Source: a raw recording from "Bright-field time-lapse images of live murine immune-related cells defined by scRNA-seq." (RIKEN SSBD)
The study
The depositors filmed single live mouse cells without labels, then isolated each with an automated cell picker and profiled it by single-cell RNA sequencing, which gave its type. One set covers three cell lines (T cell, leukemia, hematopoietic progenitor), the other primary blood CD4+ T, CD8+ T and B cells.

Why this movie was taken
It is one of many recordings in a collection pairing bright-field movies with sequencing-defined cell types; it was not chosen for a particular event. It shows one cell assigned to the leukemia line, from the three-line set, apparently imaged as a mixture (inferred from the file name). Greyscale transmitted light, Nikon Ti2-E, 20x objective, one focal plane; brightness is optical contrast and depends on focus, not a reporter. 30 frames, 1 min apart, 0 to 29 min. Single panel, 32 x 32 µm, enlarged 4x to 0.08 µm per pixel, fixed contrast, no frames dropped or averaged. The crop appears re-centred on the cell in each frame (inferred), so travel across the dish cannot be read. No treatment, stimulus or control is recorded; medium, temperature and substrate are unknown.

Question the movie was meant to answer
What do the outline, surface and internal texture of this cell look like over 29 min, and do they change?

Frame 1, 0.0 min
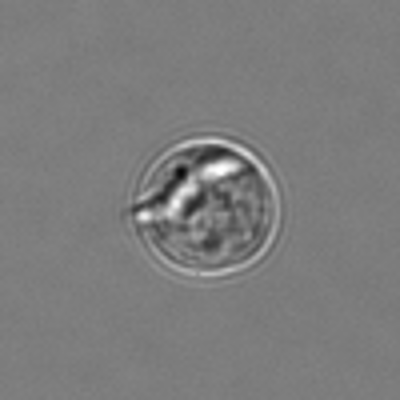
The cell is a single mouse leukemia-line cell, identified by later sequencing rather than by its appearance. Leukemia cells of this kind generally grow in suspension: a large nucleus fills much of the cell, the surrounding cytoplasm holds mitochondria and vesicles, and an actomyosin cortex under the membrane sets the surface tension. Even cortical tension rounds such a cell, while local actin assembly or weakening of the cortex lets it push out ruffles, blebs or a trailing process. With no stimulus recorded, the movie probes this spontaneous behaviour over 29 minutes.

At the start the cell is mostly rounded, about 11 µm across, with a smooth, continuous margin suggesting an intact membrane under fairly even tension. It is not symmetric, though. A high-contrast ridge crosses one side and reaches the margin, where it ends in a small point projecting slightly past the outline. The cytoplasm and nucleus on the larger side look granular, whereas the sector beyond the ridge is smoother, as if organelle-poor. The ridge could be a membrane fold or ruffle, the base of a broad bleb, or debris lying on the cell; one focal plane cannot separate these. If it is living surface, it should remodel within minutes. The nuclear boundary cannot be traced, and nothing indicates division or death.

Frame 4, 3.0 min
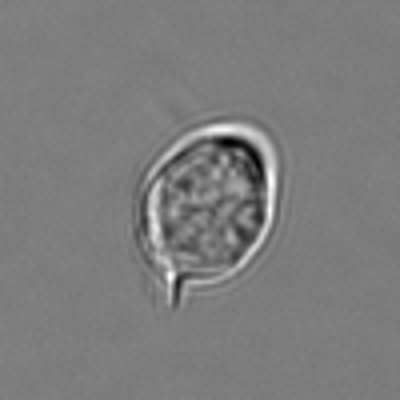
The cell is actively remodelling its surface, pushing out and reshaping thin, sheet-like folds within a minute or so. The ridge is gone by 1 min, leaving a nearly round cell with only a faint, out-of-focus projection at its edge. By 2 min a curved, smooth veil sweeps from one flank past the pole, reaching about 4 µm beyond the granular body. By 3 min a straight spike of about 2-2.5 µm stands there, with a thin double contour still running from its base along one flank, so part of the sheet remains. A very faint, defocused fan of streaks also touches the flank on nearly the other side; it may be a second sheet above or below the focal plane, or debris. The body is ovoid, about 13-14 by 11 µm.

This turnover weakens the debris explanation for the ridge, and the flattened shape fits a ruffle better than a rounded bleb. Branched actin assembly probably drives such a sheet, with folding or retraction narrowing it; nothing here labels actin. The spike could also be the sheet seen edge-on, since the cell may be rolling. Granules stay out of the veil, as expected if it is too thin for organelles. The thick rim opposite the spike may be clear cytoplasm or a focus effect.

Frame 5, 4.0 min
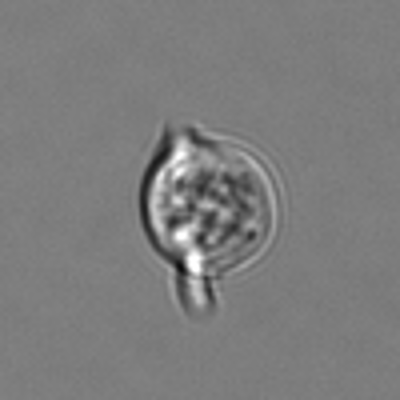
The cell has rounded up again while its surface keeps protruding, now at two places. The body has returned from an ovoid to a near-circle about 11 µm across, as expected if cortical tension is pulling it back, although a rolling ovoid could also look rounder end-on. Where the thin spike stood, a blunt process now extends about 3 µm and is nearly as wide, and a second, shorter, blurred projection rises from almost the opposite pole.

The spike may have widened as actin assembled or cytoplasm entered it, but a sheet turning from edge-on to face-on would look the same. That would favour the earlier edge-on reading. The two projections could be separate, or the two ends of one fold passing over the cell out of focus. The process lacks visible granules, so it still looks organelle-poor. The granules in the body look coarser, but the rim contrast has also changed, so a focus shift or rotation could explain this without internal reorganisation.

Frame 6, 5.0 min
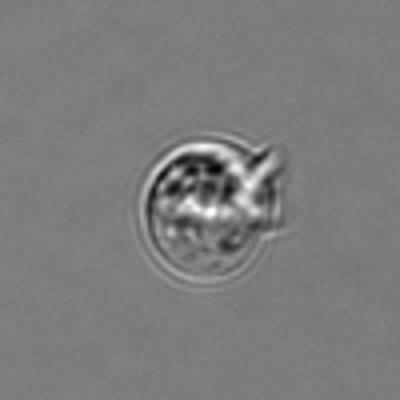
The cell keeps its body round while the surface folds are rearranged within a minute, and rolling now looks like a large part of the change. The body is still a near-circle about 11 µm across, so cortical tension and volume seem steady. The blunt process and its near-opposite partner are gone from their former places. Instead, a short, stubby ridge and a fine point project about 1-2 µm from one flank, with a straight edge between them and branching ridges running back over the body.

This arrangement favours the one-fold reading: a single pleated sheet, its corners showing as the two projections. Retraction of the old processes and growth of new ones nearby would also fit, and one-minute sampling cannot exclude it.

Inside, coarse granules crowd one half, a strongly refracting band crosses the middle, and the other half is smoother. Because the outline shifted at the same time, the cell has probably turned a different face to the focal plane; organelle redistribution is possible but not shown.

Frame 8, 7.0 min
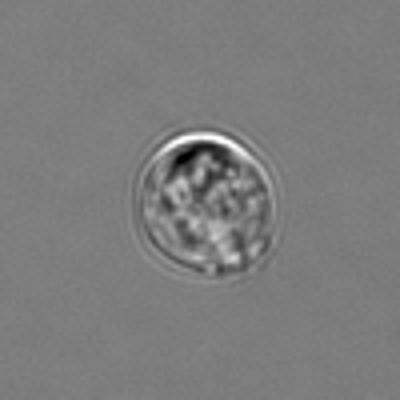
The cell no longer extends any process past its outline: the folds have either been drawn back or turned above or below the focal plane. By 6 min the ridge and point are gone, and the body is a slightly tapered oval, about 12 by 11 µm, with one blunt corner. By 7 min it is rounder, with a smooth, strongly refracting cap at one pole and small notches at the opposite margin. Those notches could be the fold lying flat against the body, while the cap could be a shallow bulge of clear cytoplasm or a curved, tilted surface acting as a lens.

Actin disassembly with cortical tension could reabsorb a fold within a minute, but continued rolling explains the outline as well. Granules now spread across most of the body, so the earlier granular and smooth halves were probably a matter of viewing angle, not lasting organelle segregation. The margin stays continuous and the size steady, with no sign of swelling or lysis.

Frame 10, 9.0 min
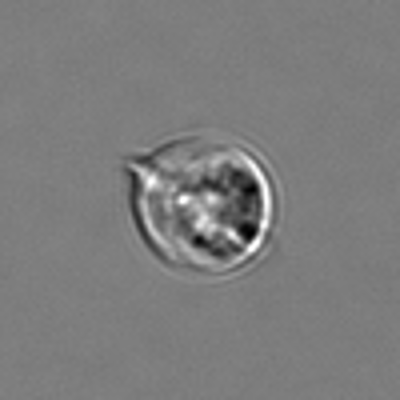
The cell briefly shows two unlike poles, which then both shift round the same way. By 8 min the smooth cap has become a shouldered bulge about 6-7 µm wide. A very faint, defocused fan of streaks lies beyond it; it may be a thin sheet out of the focal plane or passing debris. Opposite, where the notches were, a ragged tuft of folds and a fine spike reaches about 2-3 µm past the body. This supports the earlier idea that the notches were folded membrane, so the folds had probably not been fully reabsorbed.

By 9 min the bulge has flattened and the tuft is replaced by one short point on a different flank, again facing a strongly refracting rim. The dark contents shift by about 90°, and the point lies about 135° from the tuft. Rotation of the whole cell could carry both poles, but the unequal angles mean a simple in-plane turn is not enough; tipping, or retraction and regrowth elsewhere, must contribute. A clear crescent now flanks the point while coarse granules lie toward the far rim, as if a thin sheet wraps the body.

Pressure on a weakened cortex could raise such a bulge, while folded membrane gathers opposite. Migrating leukocytes have a front and a trailing uropod, but the re-centred crop hides travel, so migration polarity is unproven.

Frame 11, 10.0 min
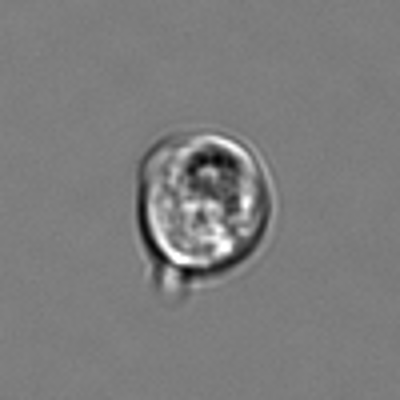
The cell shifts its surface process and its dark contents round in the same sense again, now opposite to the swing seen between 8 and 9 min, so it probably tips or rocks rather than spinning steadily in one direction. The short point is gone from its flank, and a blunt, blurred process about 2-3 µm long now projects roughly 100-110° further round. The coarse, dark granules have swung only about 60°, so the two still lie on nearly opposite sides but have not moved in step. Inside, the finer pattern of spots does not match the previous minute after any simple in-plane turn better than chance. The shared direction favours some whole-cell rotation; independent retraction and regrowth of the process remains possible, and one-minute sampling leaves the path unseen.

Any turn is not purely in-plane: the rim contrast has reversed around much of the margin and the process is out of focus, probably tilted above or below the body, which could explain its blunter shape. Smooth, granule-poor margins remain on two flanks, so some local remodelling may accompany the turn. What drives it, cell motility or fluid flow, cannot be told here. The body stays about 11.5-13 µm across with a continuous margin.

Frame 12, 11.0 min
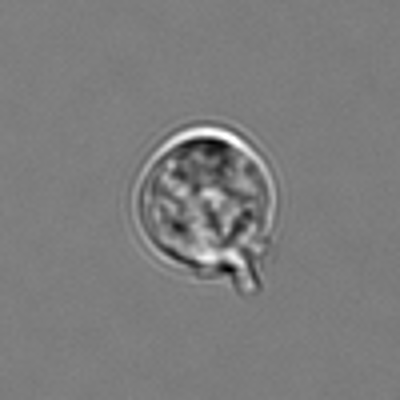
The cell now holds a well-defined, stalk-like process joined to its surface, while the body has rounded to about 11-12 µm. The blurred process of 10 min is replaced, about 45-50° further round, by a sharp, parallel-sided one about 3 µm long and 1.5-2 µm wide. Its base runs into a refracting band at the cell margin, and dark lines inside the body converge toward it, so it is probably a gathered fold or a narrow extension of cortex and cytoplasm. Small bumps on both sides suggest more pleated membrane nearby.

The same process tilting into focus could explain the change. The internal texture and the darkest region shift the same way but by only about 20-25°, less than the process does. A small whole-cell turn therefore fits the contents, while out-of-plane rolling, local remodelling or both are needed to place the process. A uropod-like tail is possible, but neither attachment nor migration is shown. The bright opposite cap may be only curved-edge refraction.

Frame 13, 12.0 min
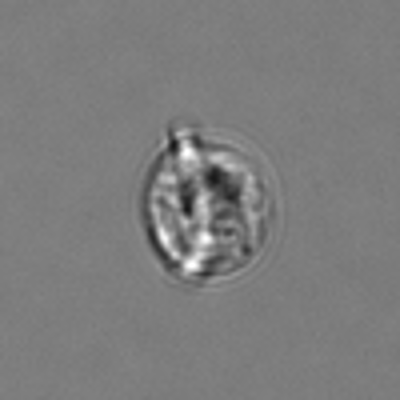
The cell now shows a short, squared-off stub almost opposite the former stalk, and a fold seems to run from it across the body. The stub is about 2 µm wide and reaches 1.5-2 µm past the margin. Irregular bright and dark streaks continue from its base toward a strongly refracting spot at the far pole, setting off a narrow lens-shaped sector along one flank. This resembles the ridge at 0 min and fits a pleat of membrane lying over the cell, its end showing as the stub.

The cell has probably rolled, bringing this pleated face into view. The bright cap has vanished and the rim contrast has changed, so a focus shift also contributes. Retraction of the stalk and growth of a new process within the minute remains possible, since the path between was not sampled. The body is slightly oval, about 11 by 10 µm, with a continuous margin; its coarser texture may be overlying folds rather than moved organelles.

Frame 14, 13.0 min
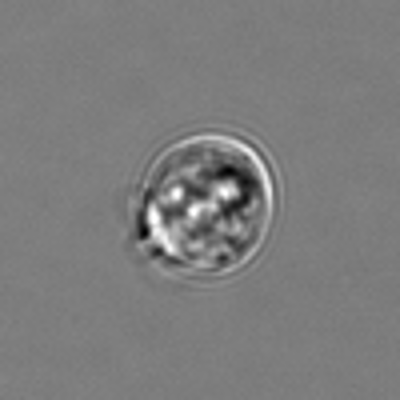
The cell has smoothed most of its visible surface and rounded to about 11 µm, leaving its folded membrane confined to one flank. The squared-off stub and the streaks crossing the body are gone. A low, ragged shoulder now rises less than about 1 µm past the margin, roughly 100° round from the stub, backed by a strongly refracting band about 4 µm long. The rest of the outline is thin and even, as expected of a cortex under uniform tension.

A roll could carry the pleat from the cell's face to its edge, putting it in profile. However, a dark internal patch and the refracting flank both keep nearly their former places, so a simple in-plane turn fits poorly; the cell may instead have flattened or retracted the pleat locally.

With no streaks overlying it, the body still shows coarse spots about 1 µm across, so its texture is probably partly internal: vesicles, mitochondria or chromatin, indistinguishable here.

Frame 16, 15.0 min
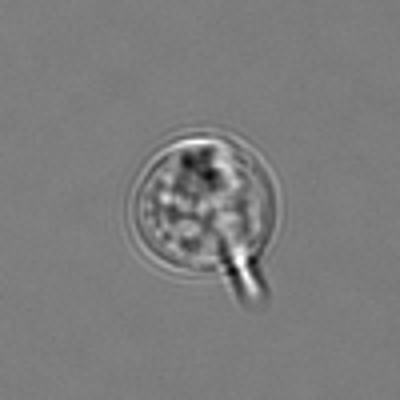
The cell probably changes its own shape here, stretching into a tailed form and rounding up again within two minutes. At 14 min it is about 13.5-14 by 9.5-10 µm, with a smooth, rounded pole opposite a flared base drawn into a spike and a small nub. The base grows from the flank that held the pleat, while the dark internal patch stays on the far side, so the cell probably extended this region rather than rolled it into view. Granular texture reaches into the base, so cytoplasm seems to enter it, unlike the thin early veil.

By 15 min the body is again a near-circle about 11-12 µm across, bearing one straight process about 4 µm long. The dark patch lies about 50° and the process about 70° further round in the same direction, suggesting some turning. An in-plane turn alone cannot round an elongated body, though tipping it end-on could. Actomyosin contraction could also draw the flared base into this stalk. The tailed form resembles a leukocyte uropod, though migration remains unseen.

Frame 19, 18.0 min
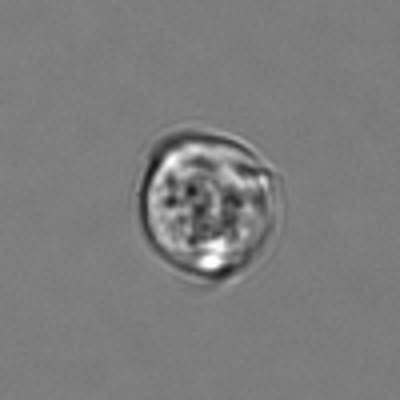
The cell loses its long process over two minutes while its body stays about 11-12 µm across, so folded surface is being taken in or turned out of profile without evident swelling. By 16 min the 4 µm process is a nub about 1-2 µm long, with a refracting pleat running from its base along one flank. The dark internal patch and the nub have both moved round in the same direction, again suggesting some turning. By 17 min nothing projects, but a band crosses the body, with a dark patch now on its other side.

Rolling that brings a pleated sheet face-on would explain this, and makes the "stalk" of 15 min more likely a fold seen edge-on than a true stalk. Cortical contraction could also have shortened it.

By 18 min the band is replaced by a refracting tapered pole and a small sharp corner about 110° away, possibly two ends of one fold. The outline becomes slightly angular, so cortical tension may be uneven, although tilt could contribute. The continuous margin gives no sign of lysis.

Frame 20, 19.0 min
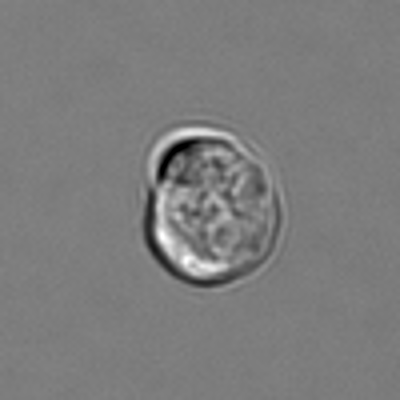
The cell now bulges at one end, forming a smooth dome about 7 µm wide and stretching the body to roughly 12.5 by 10.5 µm. A distinct notch marks one side of the dome, and a shallow dip lies on the other, near the former sharp corner. Pressure pushing out a weakened stretch of cortex could produce this broad bleb or lobe, with stiffer cortex holding the notch. The refracting pole opposite has widened into a granule-poor crescent in roughly its old place, so simple in-plane turning is not the main change.

The dome's rim contrast is reversed relative to the rest of the margin, so it probably sits above or below the focal plane; a tilting lobe could therefore look newly formed. Texture shows within the dome, suggesting granular cytoplasm has entered it or the body overlaps it. A ring about 2 µm across toward the crescent may be a vesicle or nuclear structure. One notch is not evidence of division.

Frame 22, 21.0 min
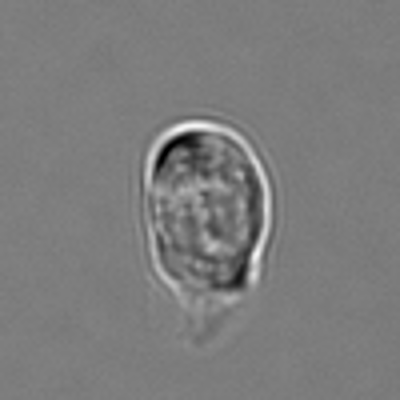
The cell takes on a tailed, front-to-back shape again, with its body lengthening and thin membrane spreading from one end. At 20 min the dome has broadened into the body, its side notch displaced away from the tip. A faint veil now fans about 3 µm beyond the opposite pole, where the refracting crescent was. By 21 min the body is about 14 by 10 µm, the notch is gone, and the veil has narrowed to a triangular tail about 4 µm long with a sharp shoulder at its base.

The dome's dark edge keeps its place throughout, so real elongation explains this better than in-plane turning. Cytoplasm may be flowing into the dome while cortical contraction gathers the veil into a tail, as in amoeboid leukocytes, though tilt could narrow it too. The dome's rim contrast now runs around most of the margin, so focus or tilt also changed, and the 19 min dome looks less like an isolated bleb. This resembles the 14 min shape, but the veil lacks visible granules.

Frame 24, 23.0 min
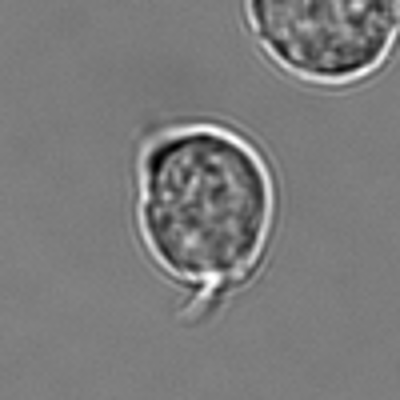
The cell keeps a single tail while the body behind it shortens and rounds, so this front-to-back shape now lasts at least four frames, longer than the 14 min episode. By 22 min the broad tail has become a sharp point on a teardrop about 15 µm long, with refracting pleats at its base and streaks running from it across the body. By 23 min the body is about 12 by 10.5 µm and the tail is a narrow, bent stalk about 3-4 µm long with a pinched, refracting base. Cortical contraction probably gathers the veil into a stalk, as in a uropod, although its swing between frames suggests turning or tilt as well. A low shoulder with a blurred, veil-like edge now rises opposite, perhaps a new protrusion, although a faint, defocused shadow just beyond it suggests that an out-of-focus object may lie nearby.

A second, round cell enters from the dome's side at 22 min, and the gap narrows from about 8 to 6.5 µm by 23 min. That is relative motion: it fits dome-first crawling, but the neighbour or fluid could be moving instead.

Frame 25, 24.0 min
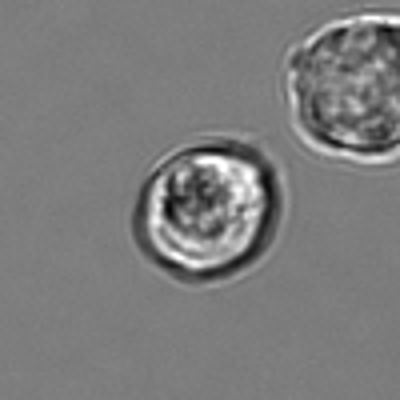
The cell loses its tailed, front-to-back shape and rounds up to about 12 µm across, probably while changing its own height in the dish. The stalk and the opposite shoulder are both gone from profile. The rim contrast has reversed around the whole margin, while the neighbouring cell keeps its former rim, so a focus shift shared by both cells is unlikely. The cell has probably lifted, sunk or tipped, which makes vertical movement a stronger explanation for the 21 min rim change as well.

Cortical contraction could have drawn in the tail, but tipping could equally hide it above or below the body. Curved streaks now run inside one margin around an off-centre coarse region; they may be gathered folds or defocused edges, and do not prove that organelles have moved.

The gap to the neighbour narrows to about 3 µm without contact. The neighbour's margin has also become uneven, with a small nub, so it too is rolling or remodelling, and which cell approaches remains unknown.

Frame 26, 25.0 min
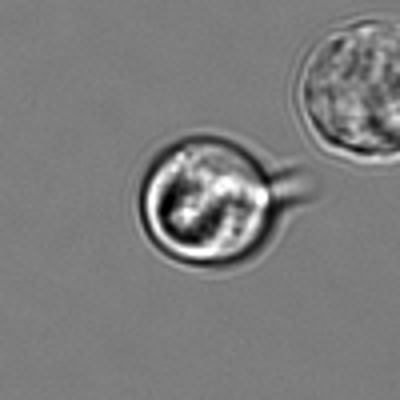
The cell again holds a process about 4 µm long on a body that is now almost circular, so its folded membrane is once more gathered at one site while cortical tension keeps the rest smooth. A refracting spot marks the base, and an irregular band runs inward from it, dividing a smooth sector from coarse, dark contents. This resembles the ridges at 0 and 12 min and fits a pleat continuing from the process over the body. The process flares and blurs outward, so its far end probably lies out of focus.

The process now points to the neighbour's side, about 100° round from the 23 min tail. The cell has therefore not kept one tail at one end, and dome-first crawling gains no support. The darkest internal spot keeps its place although the dark area spreads, so tipping of a hidden fold or new extension fits better than in-plane turning. The body looks narrower, about 10.5 µm, but its rim is also sharper, so shrinkage is not shown. The neighbour has smoothed its margin. The gap between the bodies widens from about 3 to 4.5 µm, but the blurred process reaches to within about 2 µm of the neighbour without visible contact.

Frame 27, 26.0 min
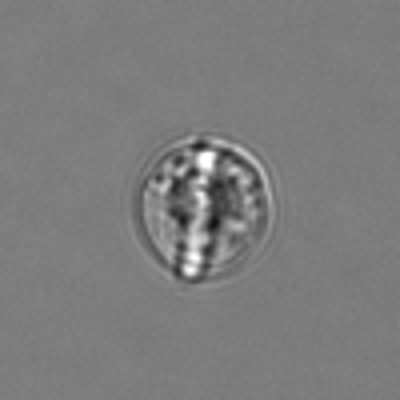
The cell has probably rolled its folded surface onto the face we are looking at. The 4 µm process is gone from the flank, and a narrow, wavy, refracting band now crosses nearly the whole body, with a bright spot near each end and one end just passing the margin. This strengthens the reading from 0 and 12 min of one long pleat that looks like a stalk in profile and a ridge face-on. Retracting the process and raising a new ridge within the minute remains possible, but the large dark internal patch is also replaced by smaller spots beside the band, as a whole-cell turn would produce.

The body stays about 10.5 by 11.5 µm. Its margin has no paired indentations, so the band is unlikely to be a division furrow. The rim is thinner and fainter, so focus or height has changed too.

The neighbour has left the field, a relative shift of at least about 7 µm in a minute. Drift or rolling explains that speed easily; fast crawling is not excluded. No lasting contact formed in the sampled frames.

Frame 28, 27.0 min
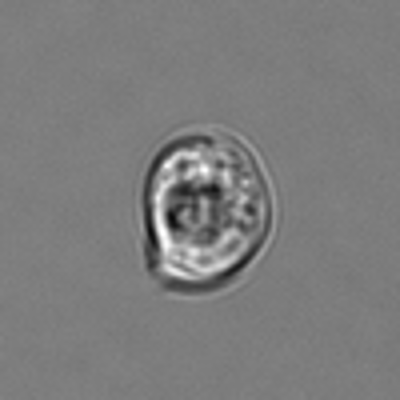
The cell has probably rolled about the line joining the two ends of its pleat, moving the fold from its face to one flank. The band across the body is gone. A small corner with layered streaks now sits about 3 µm from the band's former projecting end, while a broad, refracting flank runs from there to near its other end. Flattening of the fold into the surface is also possible, and similar rim contrast continues past the corner, so part of the flank may be edge refraction from a height change.

The body now measures about 12.5 by 10.5 µm, a modest elongation that could be real or a new view of an uneven cell.

With no band overlying it, a dark, off-centre region about 5 µm across is exposed, surrounded by spots of about 0.5-1 µm. Part of the nucleus ringed by organelle-rich cytoplasm would fit, but no nuclear boundary is resolved, and a fold beneath could contribute. The margin remains continuous.

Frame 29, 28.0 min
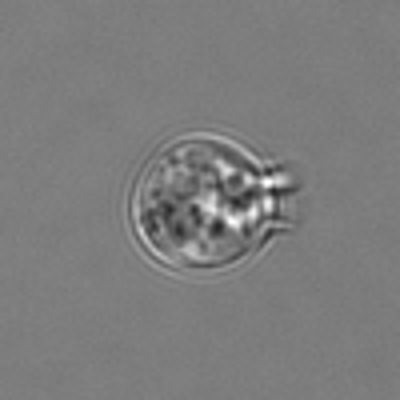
The cell has rounded to a near-circle about 11 µm across and now carries a broad, collar-like process, so its spare membrane again lies in profile at one site. The process is about 4-5 µm wide and reaches roughly 2-3 µm out. It has two roughly parallel edges, one thick and strongly refracting and one thin, with clear, granule-free material between them. That fits a thin sheet or open pleat with folded margins better than a solid stalk. One body flank runs nearly straight into its base, as if the cortex is drawn toward it.

The process lies far round from the 27 min corner, and the rim contrast has changed, so the cell has probably rolled or tipped; rapid actin-driven spreading remains possible.

The dark 5 µm region has given way to scattered spots of about 1 µm, which weakens its reading as nucleus: a fold or depth effect may have contributed. A ring about 2 µm across near the base could be a vesicle or overlapping pleats.

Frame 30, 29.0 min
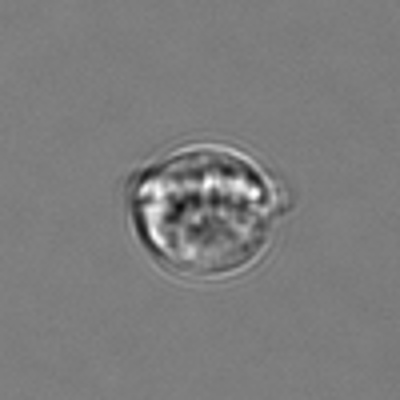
The cell has most likely rolled its folded surface face-on again, returning to the arrangement of 26 min. The collar is gone. A refracting, dark-edged band about 9-10 µm long now crosses the body off-centre, running from a low shoulder on one flank to a faint nub reaching about 1-1.5 µm past the opposite margin. The nub lies close to where the collar stood, so a simple in-plane turn is unlikely; tipping about an axis near the collar, partial retraction, or both would fit. A second refracting strip along the flank below the shoulder may be folded membrane or edge refraction. The 2 µm ring is no longer visible, leaving its identity open.

The body remains a near-circle of about 11 µm with a continuous margin. Over 29 min, the cell repeatedly elongates and rounds up, without visible division, lysis or sustained swelling. One persistent pleat, repeatedly turned and reshaped, explains much of the changing outline and texture, although actin-driven regrowth between frames cannot be excluded.

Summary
This leukemia-line cell combines a mostly round body, probably held by cortical tension, with a patch of mobile, folded surface. No label shows actin or myosin, so both are inferred. A ridge crossed the body at 0 min, a thin veil reached about 4 µm out at 2 min, and by 3 min a spike and a thin flank contour remained on an ovoid body. Between 8 and 10 min a process and the dark contents swung one way and then back, by unequal angles, which suggests tipping or rocking rather than a simple turn. The cell also elongated with a tail at 14 min and rounded again by 15 min, bearing a straight 4 µm process. A longer tailed episode ran from about 20 to 23 min and ended in rounding at 24 min, when reversed rim contrast suggested tipping or a height change. A neighbour appeared at 22 min, came within about 3 µm at 24 min, and was gone by 26 min, without visible contact. From 25 to 29 min, a process in profile alternated with a band across the body, as one rolling pleat would.

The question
The movie answers this partly. The outline clearly changes: the body is usually a near-circle of about 11-12 µm, but it stretches to about 13-14 µm at 3 and 14 min and 14-15 µm at 21-22 min, then rounds up. The surface is smooth over most of the margin, with one or two folds, spikes or sheets that alter within a minute (0, 2, 9, 15, 28 and 29 min). The internal texture is coarse, and its pattern is largely replaced from one minute to the next: only 2 of 29 successive pairs match better than chance even after allowing for an in-plane turn, against 22 of 29 in a quieter leukemia cell of the same set. Rolling, overlying folds and focus changes prevent us from showing that organelles moved. No nuclear boundary is resolved. The margin stays continuous, without visible division or lysis.

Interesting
First, one pleat may persist and look like a stalk in profile and a ridge face-on (15, 25, 26 and 29 min). It could be a stable membrane reserve. I am only moderately confident: in another movie of the set, a cell with a smooth margin shows a two-pronged fold one minute later, so rapid regrowth is also plausible. Fast three-dimensional imaging with a membrane dye would separate rolling from regrowth.

Second, a tailed shape appears at 2-3 min, 14 min and around 20-23 min. It could be intermittent uropod-like polarity without a recorded stimulus, but the process at 25 min lies about 100° from the preceding tail, so no lasting axis is shown. Uncropped tracking with actin and myosin reporters, plus a uropod marker such as PSGL-1, would test it. In T cells, blocking Rho-kinase or myosin II attenuated ezrin-induced uropod formation (PMC3619129), but in confined chronic lymphocytic leukemia lines ROCK inhibition left elongated cells, probably from poor tail release (PMC9763939). Inhibitors could therefore either prevent the tail or prolong it.

Third, the target cell's rim contrast reverses repeatedly, clearly at 10, 18 and 24 min, and at 24 min the neighbour's does not. Three other cells from the set (leukemia, T and progenitor) keep a bright outer rim in every frame. The cell may have weak or changing attachment to the dish. I am moderately confident of height changes or tipping, but not of their cause. Focus stacks, interference reflection microscopy and tracer beads would distinguish detachment, active movement and fluid flow.

